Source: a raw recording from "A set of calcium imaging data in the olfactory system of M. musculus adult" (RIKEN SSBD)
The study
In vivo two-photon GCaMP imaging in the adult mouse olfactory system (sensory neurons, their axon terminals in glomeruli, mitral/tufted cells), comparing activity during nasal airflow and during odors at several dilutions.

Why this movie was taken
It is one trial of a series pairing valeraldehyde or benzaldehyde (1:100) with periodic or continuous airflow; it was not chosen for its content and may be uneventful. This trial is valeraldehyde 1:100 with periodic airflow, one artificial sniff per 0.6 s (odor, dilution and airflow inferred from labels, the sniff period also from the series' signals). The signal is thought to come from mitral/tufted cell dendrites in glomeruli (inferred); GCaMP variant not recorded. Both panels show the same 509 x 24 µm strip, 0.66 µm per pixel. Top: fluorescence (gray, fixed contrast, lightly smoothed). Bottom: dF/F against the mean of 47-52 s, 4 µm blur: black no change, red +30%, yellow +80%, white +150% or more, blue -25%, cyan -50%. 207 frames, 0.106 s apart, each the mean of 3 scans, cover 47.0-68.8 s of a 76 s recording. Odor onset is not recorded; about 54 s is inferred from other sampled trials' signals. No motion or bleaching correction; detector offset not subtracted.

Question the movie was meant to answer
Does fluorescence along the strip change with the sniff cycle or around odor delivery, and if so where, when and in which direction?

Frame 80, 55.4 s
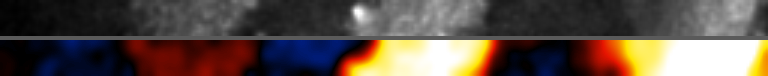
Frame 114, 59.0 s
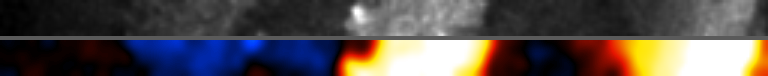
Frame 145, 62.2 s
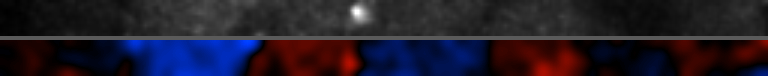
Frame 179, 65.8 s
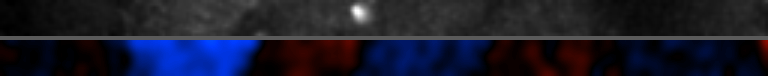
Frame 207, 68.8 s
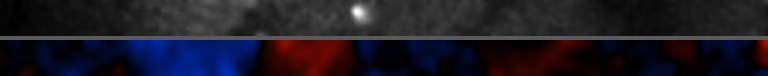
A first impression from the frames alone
A border cell integrates the odor pulses and drains over seconds. Seen: a cell-sized body absent from the early frames becomes a separate lobe in the fluorescence by about 57-60 s. Its level between pulses climbs from a few percent to over 40%, and it remains raised for about 2-4 s after the adjacent glomerulus is back at its mean. It is not explained by spill from the glomerulus, because it is bright in that glomerulus's troughs and after its return. Inference: probably a juxtaglomerular cell with slow calcium clearance, sustained firing or slow modulatory input. It turns a pulsed input into a ramp that could report odor duration or drive slow inhibition, such as the later undershoot.

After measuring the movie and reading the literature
A cell beside a glomerulus accumulates sniff pulses
In one mouse's olfactory bulb, one cell-sized body at the edge of an odor-activated cluster (a glomerulus) brightens step by step over successive sniffs of valeraldehyde and fades over seconds in 3 of 3 trials, while the cluster beside it falls back after every sniff; why is not known.

What cannot be tested comes first: there is no cell label, no spiking record and no change of odor duration, so cause and function stay open. The count is one body, in three valeraldehyde and three benzaldehyde trials of one field.

During valeraldehyde a glomerulus brightens with each 0.6-s sniff and falls most of the way back between sniffs. At its left border, under a compact bright spot, sits a body about 10 by 12 µm that does not reset. In this movie its level in the glomerulus's troughs climbs from -4 to 124% over about nine sniffs, while the glomerular troughs stay at 5-31%. After odor the glomerulus dips below rest; the body is still about 70% up and takes 3-5 s to come within 10-20% of baseline. All three valeraldehyde trials show this.

Spill is not enough: no patch of that glomerulus builds up by more than about a quarter of the body's rise, and no other region of the strip combines build-up and tail in any of the three trials. Tails without build-up do occur in or near the far-right glomerulus. Motion of the bright spot predicts a small part, 5 of 147 points here, although up to a third of the last weak tail in trial 84. Averaging three scans cannot create a two-second tail in one place only (inference).

A leaky integrator, as the first reader proposed, fits: a share of local glomerular signal plus a 2.3-s memory predicts each held-out valeraldehyde trial with R2 0.96-0.97, against 0.61-0.71 without memory.

Benzaldehyde is less tidy. The same kernel does worse in all three trials (R2 0.74-0.89). In the two periodic ones the body does not build up during odor, but does so after it, when its glomerulus rebounds. This may mean odor-dependent drive, or mixed light from the two sides of the border. In the continuous trial the decay looks faster or not, depending on which neighbour is subtracted.

Slow calcium clearance in a soma is the simplest cause (inference). A role in the later undershoot is unsupported: with continuous benzaldehyde the glomerulus stays at -30 to -36% for about 7 s with the body also below rest.

The record has no paper text and the source paper was not found. Slow, heterogeneous decay and slow-rising responses of glomerular-layer cells are published (PMC4219419), as are juxtaglomerular cells needing several inhalations to peak (PMC6397951). What remains is a clean single-cell example beside its sniff-resolved glomerulus.

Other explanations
1. Sustained firing or slow synaptic/modulatory drive: about 25-30%. For: odor dependence of the fit; in 81 decay tau is 0.8-1.0 s if only the right glomerulus is subtracted. Against: subtracting the left region as well gives 1.35-2.8 s, so the test does not decide. Spikes are not recorded.
2. Spill from the glomerulus: rejected as sole cause, because the glomerulus is below baseline while the body is at +72 to +90% in 3 of 3 trials. It probably supplies much of the fast ripple (inference from the 0.35 edge term).
3. Displacement of the bright spot: rejected as main cause, but a real minor part of the late tail and probably of the red/blue pair on the spot. Depth motion was tested only through the spot's own brightness, so it is unlikely rather than excluded.
4. A dendrite, or two overlapping cells, rather than one soma: about 10%; one narrow plane cannot separate them.
5. The body driving the glomerulus's undershoot: unsupported. Both fade together after valeraldehyde, but in 81 the glomerulus stays at -30 to -36% for about 7 s with the body below baseline. One cell cannot test causation.

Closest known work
PMC4219419 (opened): closest. Glomerular-layer interneurons have highly heterogeneous, significantly slower calcium decays than tufted cells (Fig 2E caption); with 15-s odor some glomerular-layer or mitral responses rise and decay slowly or keep increasing (Fig 8 text), and neighbouring interneurons differ. Differs: the passages read do not compare a cell with its parent glomerulus sniff by sniff. Left as new: that simultaneous comparison, in one cell.
PMC6397951 (opened): juxtaglomerular somata rise and decline monotonically at various rates, some needing two or more inhalations to peak; slow somatic calcium or indicator kinetics are named as a possible mask of breathing rhythm (prestimulus data). Differs: natural breathing, 2-s or one-cycle odor.
PMC6597857 (opened): somata of one glomerulus differ in response duration; a prolonged mitral/tufted component often exceeded 4 s. Differs: 0.25-Hz artificial inhalation; the passages read show no build-up across sniffs.
PMC3578271 (opened): about 80% of responding juxtaglomerular cells lie within 20 µm of the parent glomerulus, as here; no slow integration in the passages read.
PMC13379368 (opened): periglomerular plasticity; no match in the passages read.
PMC3607817: not in the open collection.

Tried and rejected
Displacement of the bright spot as main cause. Instantaneous glomerular spill, within and across trials. Build-up common to the whole glomerulus (40 patches per trial) or found elsewhere in the strip. Repeated frames. Free leaky fits in benzaldehyde-periodic trials: at the 30-s bound, not interpretable. Faster decay in 81 as proof against passive clearance: depends on the subtraction. Complete absence of the slow component with benzaldehyde: wrong, it builds up after odor. The body as cause of the undershoot. Averaging: three scans per frame (0.106 s) cannot make a 2-s tail that the neighbouring glomerulus lacks (inference).

